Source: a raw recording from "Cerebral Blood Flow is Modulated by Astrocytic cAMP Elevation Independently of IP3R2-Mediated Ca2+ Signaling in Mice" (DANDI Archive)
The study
Astrocytes wrap the brain's blood vessels. The authors ask whether raising astrocyte cAMP changes vessel diameter, and whether this needs calcium release through IP3R2. Blue light drives cAMP production by bPAC, a bacterial adenylyl cyclase expressed in mouse cortical astrocytes by AAV.

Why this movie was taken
It is one of many recordings of bPAC and control mice given blue-light pulses of 200 ms or 3 s, and was not chosen for what it shows. This is a control male (C57BL/6j, 11 weeks, ketamine-xylazine), given 200 ms; the record does not say exactly how controls were prepared. One-photon macroscope, somatosensory cortex from above. Pink Flamindo in astrocytes brightens as cAMP rises; vessels are dark and single cells are not resolved. Left: fluorescence, fixed contrast. Right: smoothed change from the first 18 s (mid-grey none, white +12%, black -12%). Clip 0 to 119.2 s, 150 frames about 0.8 s apart, each averaging 4 raw frames. Blue light at 18.9 to 19.1 s; an even flash then is light leaking into the camera. Bleaching and motion are uncorrected; blood volume, movement and bleaching also change brightness. Scale not recorded; the view may be rotated or mirrored.

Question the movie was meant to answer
In a control mouse, does cortical Pink Flamindo brightness change after a 200 ms blue-light pulse, and if so when, where and in which direction?

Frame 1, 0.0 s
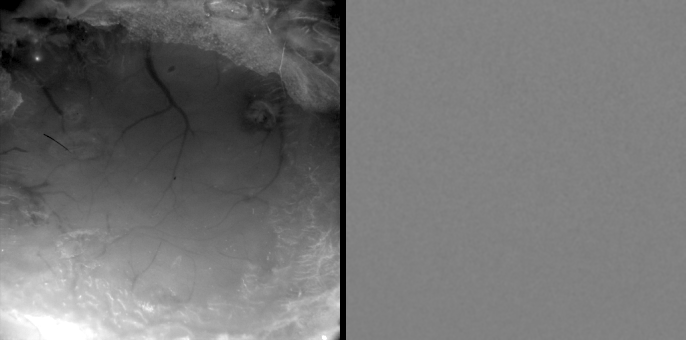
The astrocytes of this anaesthetised mouse's somatosensory cortex are at rest before the light pulse, and their cAMP, as pooled Pink Flamindo brightness, sits at its reference level: the change map is even mid-grey, with no patch of cortex or vessel territory standing out. That shows no departure from baseline, not how much cAMP the cells hold.

Astrocytes tile the cortex and press endfeet onto its vessels. Known from other work, noradrenaline and other Gs-coupled signals drive their adenylyl cyclases, PKA and other effectors read the cAMP, and phosphodiesterases clear it within seconds to minutes. Xylazine, an α2 agonist, probably keeps noradrenergic drive low here.

Pial vessels branch into finer twigs across the surface, dark because haemoglobin absorbs light; whether the large trunk is artery or vein cannot be told from this frame. The very bright margins are probably bone, cement or other autofluorescent tissue, so the darker cortex around the vessels is the more trustworthy place to read the sensor.

The 200 ms blue pulse would make bPAC synthesise cAMP where it is expressed. If this control lacks working bPAC, astrocytes should make little extra cAMP, and any later change must also be weighed against blood volume, bleaching and movement.

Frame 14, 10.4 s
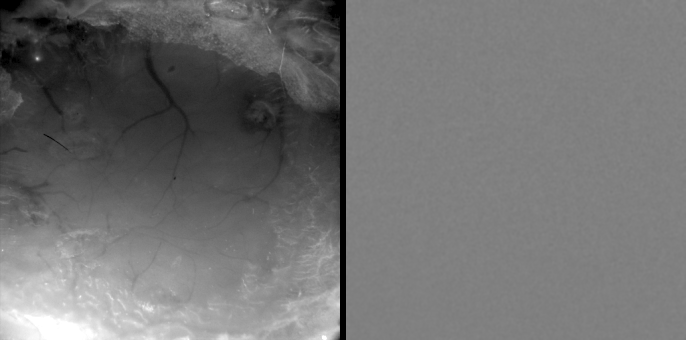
The astrocytes hold their cAMP steady through these ten seconds before the pulse: Pink Flamindo brightness stays within frame-to-frame flicker of its reference everywhere, and no wave, patch or perivascular band appears. Because these frames are part of the reference period, their average sits near zero by construction; the informative point is that there is no clear trend within it.

A flat signal does not mean an idle pathway. Adenylyl cyclases and phosphodiesterases are probably turning cAMP over at matched rates, with no noradrenergic surge large enough to show in this pooled signal, as expected under ketamine-xylazine. Small or single-cell fluctuations would be averaged away.

The pial trunk and its branches keep the same course and apparent width, and no vessel outlines emerge in the change map, so neither blood volume nor tissue movement is visibly altering the signal. Bleaching is also too slow to see so far, giving a stable baseline for judging the pulse.

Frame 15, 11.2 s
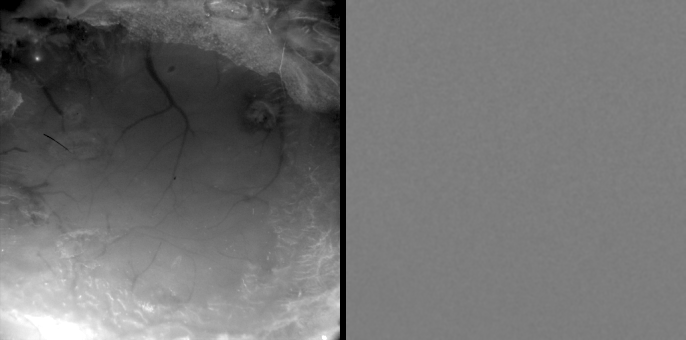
The astrocytes' cAMP did not measurably change over this 0.8 s, about eight seconds before the blue pulse. The change map is at most a trace darker, and the shift is small and nearly even across the field, with no difference between cortex and the bright non-cortical margins. A drop in astrocyte cAMP should favour sensor-expressing cortex, so this is more likely flicker in the excitation light or camera than phosphodiesterases outpacing cyclases.

The pial trunk and its branches hold their course and apparent width, and no vessel outlines appear in the map, so the frames give no sign of a change in vascular tone, blood volume or tissue position. The useful point is the size of this background wobble: a later response to the pulse would need to exceed it, persist over several frames and preferably follow cortex or vessel anatomy to be credited to the cells.

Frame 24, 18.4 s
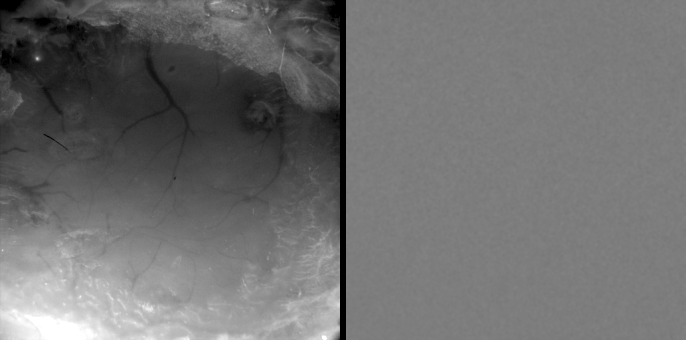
The astrocytes enter the pulse with no sign that their cAMP has changed. Over these seven seconds Pink Flamindo brightness drifts by no more than about 0.1%, and no patch of cortex or vessel territory separates from its surroundings. The small darkening at 11.2 s was not a passing flicker, however: the whole view has stayed about 0.3-0.4% below its opening level ever since. It dropped once, by almost the same fraction in cortex and in the bright margins, and then held. Astrocytes lowering their cAMP should have dimmed the cortex preferentially and more gradually, so a small step in the excitation light is the likelier cause. Cyclases and phosphodiesterases probably remain in balance, though the pooled signal would hide small or opposing changes in single cells.

The pial trunk and its branches keep their course and width, so there is no dilation, constriction or tissue shift under way that could later be mistaken for a light response. No flash shows in this frame, so it serves as the last view before any effect of the pulse. The level that a response must depart from is this stepped-down one, slightly below the nominal reference.

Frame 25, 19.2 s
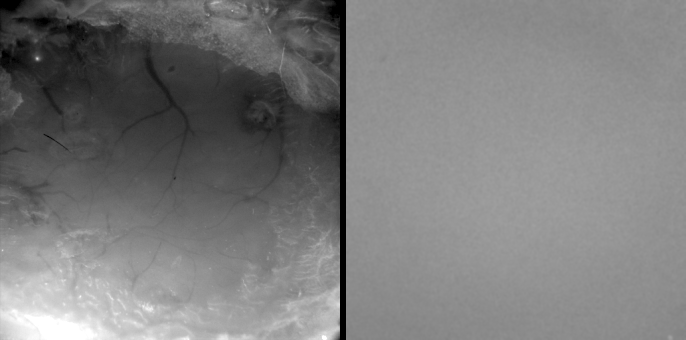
The blue pulse has just reached the cortex, but this frame does not show that the astrocytes have raised their cAMP. The map brightens within one frame by about 2.5% over central cortex and 1-1.5% over the bright margins, far more than the earlier fluctuations. The rise is a smooth, broad dome with no vessel-bound pattern. Pulse light leaking into the camera, averaged into this frame, is the likeliest cause. The dome probably follows the blue beam: the margin near the trunk's entry, nearly as bright as lower cortex, gains only about half as much light. A 3 s pulse in this same mouse gave a dome of the same shape, about 11-12% high over central cortex while the light was on.

In a bPAC mouse of this dataset, Pink Flamindo was already about 15% up when a 3 s pulse ended, so a cAMP response can start this early. Blue light can also brighten mApple-based sensors without their ligand [PMC13167472]; Pink Flamindo is built on mApple, but blue light alone changed it little in HeLa cells [PMC5544736].

The pial vessels keep their course and width, so vascular tone has not visibly responded. A rapid return to baseline would favour leak; brightness that persists or builds would need another explanation.

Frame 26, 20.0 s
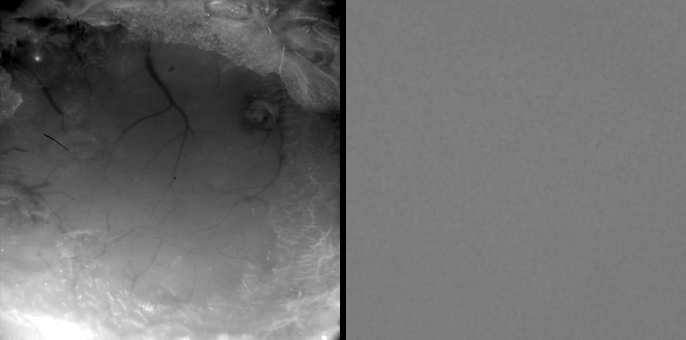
About a second after the pulse, the astrocytes show no cAMP rise: the brightening has gone within one frame, and Pink Flamindo over central cortex is back within 0.1% of its level just before the pulse. Astrocytes would have to make and then clear cAMP in under a second to produce that, whereas phosphodiesterases typically need seconds or longer. The quick return therefore strengthens the reading of 19.2 s as leaked pulse light.

A very faint dome may remain, with central cortex sitting about 0.1-0.2% higher than the margins compared with before the pulse. It has the shape of the flash, and two other control mice given 200 ms show the same brief trace. A short-lived effect of blue light on the sensor or other fluorescent tissue, or a little residual light signal, explains it better than cAMP.

The absence of a rise already argues against strong bPAC activity, because in a bPAC mouse given 3 s Pink Flamindo stayed about 15% up just after the light went off. A pulse as short as 200 ms might act more weakly, so the next tens of seconds are still needed. The pial trunk and branches keep their course and width, and none is outlined in the map, so no vascular response has appeared either.

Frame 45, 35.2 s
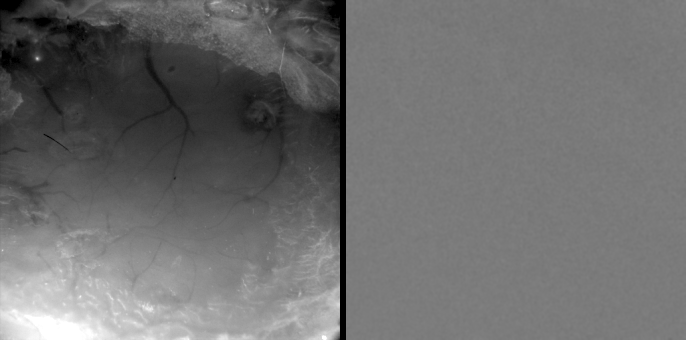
The astrocytes still show no cAMP rise sixteen seconds after the pulse. Pink Flamindo lies about 0.5-0.6% below its reference level in the cortex, slightly below where it stood before the light, with no build-up, spreading patch or perivascular band. It dipped slightly at 20.8 s, stepped back up by 0.2% at 24.0 s, equally in cortex and margins, and has since sunk slowly. The step suggests another small change in excitation light, and the slow sinking suggests bleaching. In a bPAC mouse of this dataset given 3 s of light, the cortex was still about 14% brighter at this time, so a response of that kind is clearly absent. The simplest reading is that this control's astrocytes made little or no extra cAMP. A small rise, one confined to scattered cells, or one offset by bleaching or greater blood absorption could still be missed.

The lack of a rise also argues against blue light alone driving a sizeable cAMP response through heating or arousal in this anaesthetised cortex, and against a lasting light effect on the sensor. The pial trunk and branches keep their course and width, and none is clearly outlined in the map. Any change in vascular tone is therefore too small to see here, though subtle diameter changes are beyond this view.

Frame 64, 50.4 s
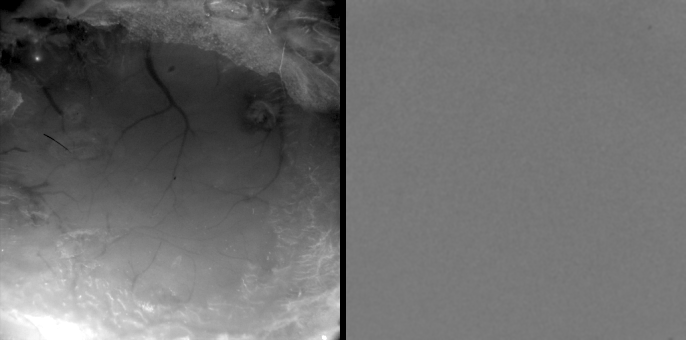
The astrocytes still show no cAMP rise 31 seconds after the pulse. Pink Flamindo has not brightened in the cortex or along the vessels. Instead it keeps sinking, to about 0.8% below reference over mid-cortex, at a steady pace of somewhat under 1% per minute that was already under way in the previous interval. The loss is unequal: about 1.1% over the bright margin near the trunk's entry, and only about 0.4% over the very bright margin on the opposite side.

A fall in astrocyte cAMP should favour sensor-expressing cortex, yet the fastest loss is in a margin that probably holds no sensor. Slow bleaching under uneven light, perhaps with a slight fall in excitation, is more likely. Other control mice of this dataset also drift down by one to two percent in two minutes. A small increase in blood absorption is possible, but no vessel stands out darker in the map, and the pial trunk and branches keep their width.

The absence of a delayed build-up further weakens the slow-response idea and fits a control with little or no bPAC-driven synthesis. A downward drift this small could hide only a comparably small cAMP rise.

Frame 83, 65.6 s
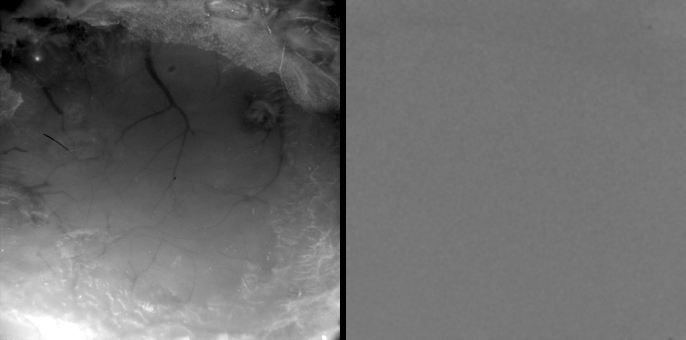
The astrocytes still show no cAMP rise 46 s after the pulse: Pink Flamindo has sunk to about 1% below its reference level over cortex, and no patch or perivascular band brightens. In a bPAC mouse of this dataset given 3 s of light, the cortex was still about 10% above its baseline at this time, so a comparable late response here is unlikely. This fits astrocytes without effective bPAC. Weak drive by 200 ms of light is the main alternative, but a 3 s pulse in this same mouse also left no lasting cortical brightening, which makes it less likely.

The slow darkening has deepened by another 0.2-0.3% in these fifteen seconds. It is strongest over the bright margin where the large trunk enters, at about 1.4%, and weakest over the opposite margin, at about 0.6%. Slow bleaching or uneven excitation explains that gradient better than falling astrocyte cAMP, which should favour cortex. The pial trunk and branches keep their width, giving no sign of a delayed vascular response.

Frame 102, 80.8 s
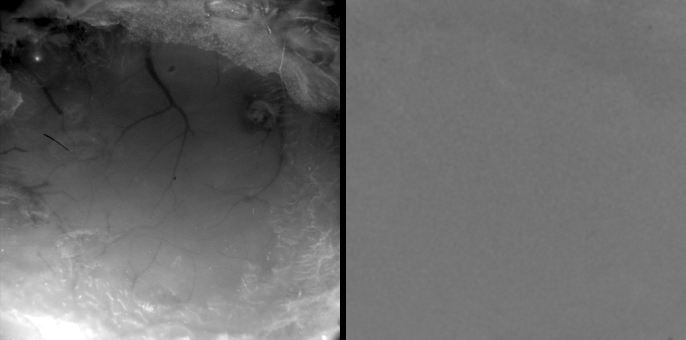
The astrocytes still show no cAMP rise about a minute after the pulse: across the cortex Pink Flamindo lies about 1.2-1.4% below its reference level, with no spreading patch. What is new is that a faint lighter streak now follows the upper part of the pial trunk in the change map, with a weaker one on the short dark vessel beside it. Hints appear from about 68 s, and the trunk's streak is steady from about 72 to 80 s. It is tiny: the trunk dims about 0.3% less than the cortex flanking it.

The streak is centred on the vessel and has no dark partner along one edge, and neither the trunk's position nor its width changes detectably. A sideways shift is therefore a poor explanation, and constriction is not established. Slightly less haemoglobin absorption, from a change in blood content, remains possible. Slower apparent bleaching over the blood-filled vessel than in the surrounding cortex is at least as likely, since vessels also lighten relative to cortex in other control recordings of this dataset. Endfoot cAMP is a weaker explanation, since the finer branches show little or nothing similar. Onset some 50 s after the light also argues against a pulse response.

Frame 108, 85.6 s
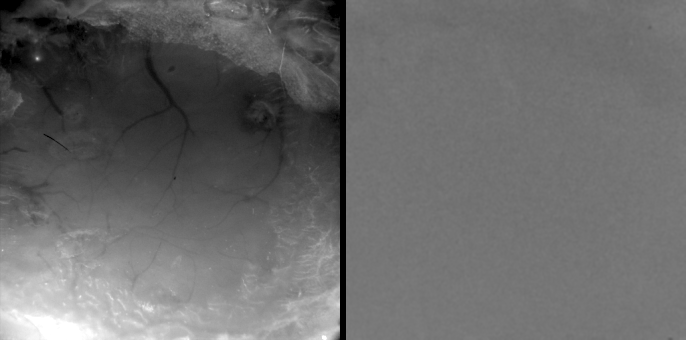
The astrocytes still show no cAMP rise 66 s after the pulse. Pink Flamindo stays about 1.2-1.4% below its reference level across upper and middle cortex, and no patch or perivascular band develops over these five seconds.

The trunk's streak persists without strengthening. It averages about 0.2% above the flanking cortex, a little less than before, and the short dark vessel beside it shows a similar difference. The branches remain close to undetectable and the trunk's width has not changed. A progressive constriction would probably narrow the trunk and might spread along the branches, so a small change in blood content, or slower apparent bleaching over blood than over cortex, remains the better explanation.

The darkening is clearest over the bright margin beside the trunk's entry and over the flap of bright tissue next to it, by about 1.6-1.75%, and weakest over the opposite bright margin. It varies little from frame to frame. Because that tissue is probably bone or cement, bleaching autofluorescence or uneven illumination explains the darkening better than falling astrocyte cAMP, which should favour sensor-expressing cortex.

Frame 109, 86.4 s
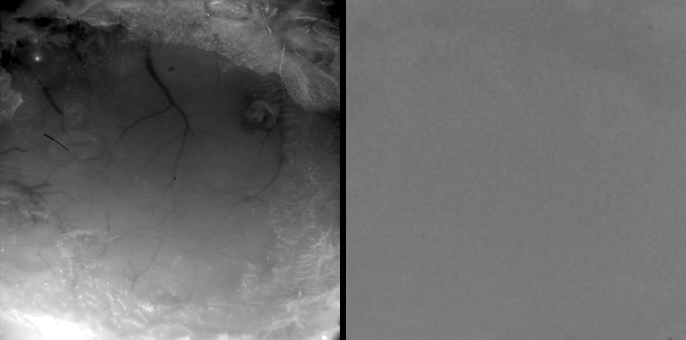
The astrocytes' cAMP did not measurably change over this 0.8 s, 67 s after the pulse. The map lightens by 0.2-0.3% in a single frame, bringing the cortex slightly nearer its reference level. The lightening is smooth, runs into the bright margins at equal strength, and has no edge that follows cortex or vessels. It is the same size as the opposite step at 11.2 s, so a small jump in excitation light or camera level explains it better than a late burst of cAMP synthesis, which should favour sensor-expressing cortex and build over several frames.

Bleaching cannot reverse this quickly, so part of the darkening since the start was probably a change in illumination rather than lost sensor. The trunk's faint streak is still present at about 0.2% and does not change with the jump, and the pial trunk and branches keep their width, so no vascular response accompanies the lightening.

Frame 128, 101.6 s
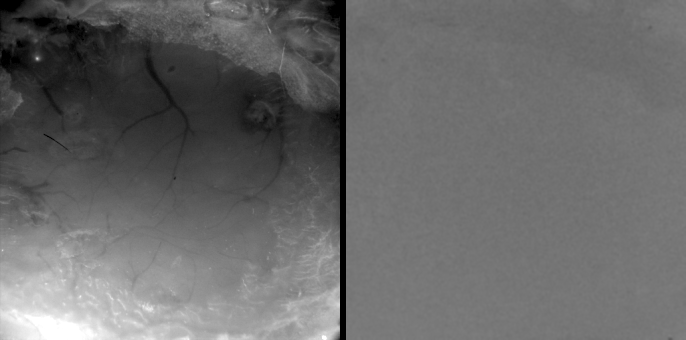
The astrocytes still show no cAMP rise 82 s after the pulse. The lightening of 86.4 s held for about ten seconds and then faded, and by 101.6 s Pink Flamindo stands about 1.4-1.6% below reference in upper and middle cortex, a loss of roughly 0.4% across the interval. No patch or perivascular band brightens. The decline is broad and strongest along the bright margin beside the trunk's entry, where sensor-bearing astrocytes are unlikely, so bleaching plus small shifts in illumination explains it better than phosphodiesterases lowering cAMP.

The pial trunk's upper streak weakened to about 0.1% through most of this interval and shows only faintly at 101.6 s. The short vessel beside it stays about 0.2% lighter than its surroundings, and the lower trunk is now about 0.14% lighter too. A slow lightening shared by several vessels fits slower apparent bleaching over blood than over cortex, with the stronger streak of the preceding interval perhaps a small, temporary change in blood content. Vessel widths are unchanged and the fine branches show little or nothing, so neither constriction nor an endfoot cAMP response is established.

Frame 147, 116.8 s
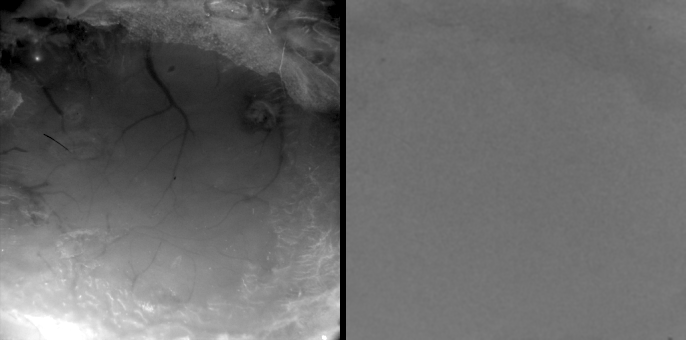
The astrocytes still show no cAMP rise 98 s after the pulse, and with the clip nearly over, no cortical response to 200 ms of blue light stands out. Pink Flamindo lies about 1.3-1.8% below its reference level across cortex, with no brightening patch or perivascular band.

The bright margin beside the trunk's entry has dimmed more than any cortex, to about 2.3%, and the border between them now shows in the map. The gap has widened steadily for more than a minute. A fall in astrocyte cAMP should do the reverse, so faster bleaching of autofluorescent bone or cement, under uneven light, is likelier. A small cAMP rise offsetting bleaching in cortex could give the same contrast, but it would not explain why the opposite margin dims least of all.

The trunk's streak is hard to see in a single frame but persists at about 0.2% when neighbouring frames are combined, and the short vessel and lower trunk are lighter as well. Vessel widths look unchanged. The result fits astrocytes without effective bPAC, though small or single-cell responses remain possible.

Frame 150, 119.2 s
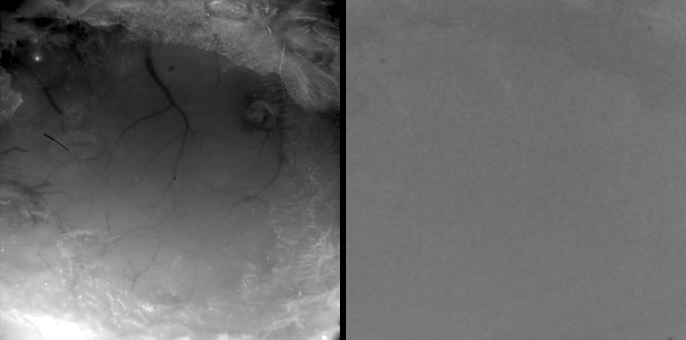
The astrocytes end the clip with no sign of a cAMP rise 100 s after the pulse. Over these last 2.4 s Pink Flamindo stays about 1.3-1.8% below its reference level across cortex, and the dimming remains clearest beside the bright margin at the trunk's entry, as bleaching or illumination drift would produce.

The faint lighter streak is plainer on the upper pial trunk at 119.2 s, at about 0.3%, with a similar one on the short dark vessel beside it. A thin dark fibre-like line on the surface, probably not a vessel, leaves a slight edge in the map, so the tissue has crept by a very small amount. That creep does not explain the vessel streaks, which lie along the vessel centres rather than along one border. Slower apparent bleaching over blood than over cortex, or slightly less blood absorption, fits better than movement, narrowing or endfoot cAMP.

Overall, the only clear pulse-locked change was the brief brightening at 19.2 s, probably leaked light, with a trace of it at 20.0 s. This fits astrocytes without effective bPAC, but one recording cannot exclude small or single-cell responses.

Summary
Astrocytes tile the cortex and press endfeet onto its vessels. Adenylyl cyclases make their cAMP and phosphodiesterases clear it; working bPAC would add synthesis under blue light. From 0 to 18.4 s pooled Pink Flamindo changed only by one even step down of about 0.25% at 11.2 s, shared by cortex and bright margins and probably an illumination change, so cAMP probably stayed steady. At 19.2 s the map brightened in a broad dome, by about 2.5% over central cortex, and by 20.0 s had returned to its pre-pulse level, with at most a 0.1-0.2% trace of the dome left. That is too fast for astrocytes to make and clear cAMP, and fits leaked pulse light. No build-up, patch or perivascular band followed through 119.2 s. Instead the signal sank at somewhat under 1% per minute, interrupted by small even steps up at 24.0 and 86.4 s, and ended about 1.3-1.8% below reference in cortex, 2.3% at the bright margin near the trunk's entry and 0.7% at the opposite margin. Bleaching and illumination drift explain this better than falling cAMP. A faint lighter streak of 0.1-0.3% became steady on the upper pial trunk from about 72 s and varied in strength, without change in vessel width.

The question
No lasting Pink Flamindo increase followed the 200 ms pulse anywhere in this control's cortex. The only clear pulse-locked change was a field-wide brightening at 19.2 s, largest over central cortex, gone by 20.0 s apart from a trace, and probably light leak. The later change was a slow decrease, not locked to the pulse. The movie answers clearly for a large, widespread cAMP rise: 20.0, 35.2, 50.4 and 65.6 s show none, whereas a bPAC mouse of this dataset given 3 s was about 15% brighter at the end of its pulse and still about 10% brighter at 66 s. Two other control mice given 200 ms also showed only a flash followed by slow decline. The movie answers only partly for rises below about 1%, responses in scattered cells, or a small rise offset by bleaching or blood absorption. It also cannot show why the astrocytes did not respond, since the control preparation and sensor expression are unverified here.

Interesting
First, the upper pial trunk, a short vessel beside it and later the lower trunk lightened by 0.1-0.3% relative to nearby cortex. Vessels drift the same way in other controls, including some given 3 s, so slower apparent bleaching over blood is a leading explanation (moderate confidence); the stronger trunk streak at about 72-80 s could add a small fall in blood content (low confidence). Its centred, one-signed shape argues against movement. Recordings without blue light, diameter tracking and haemoglobin-sensitive reflectance would separate these.

Second, a faint dome in the shape of the flash may outlast it at 20.0 s, as in two other controls, and after 3 s in this same mouse most of the excess brightness over cortex fades over one to two seconds. A short-lived effect of blue light on the mApple-based sensor or other fluorescent tissue is possible (low confidence); related mApple sensors photoswitch under blue light [PMC13167472], although Pink Flamindo alone responded little in HeLa cells [PMC5544736]. Faster frames, a sensor-negative mouse and a cAMP-insensitive sensor would test this.

Third, the cortex showed no spontaneous cAMP wave or patch over two minutes. Ketamine-xylazine may suppress noradrenergic drive, or pooling may hide local events; which one is uncertain. In isoflurane-anaesthetised mice, astrocyte Pink Flamindo rose only when noradrenergic axons were driven for ten seconds or more [PMC6981284]. Awake imaging with arousal, a β-agonist to confirm that the sensor responds, and two-photon imaging of single astrocytes would distinguish them.

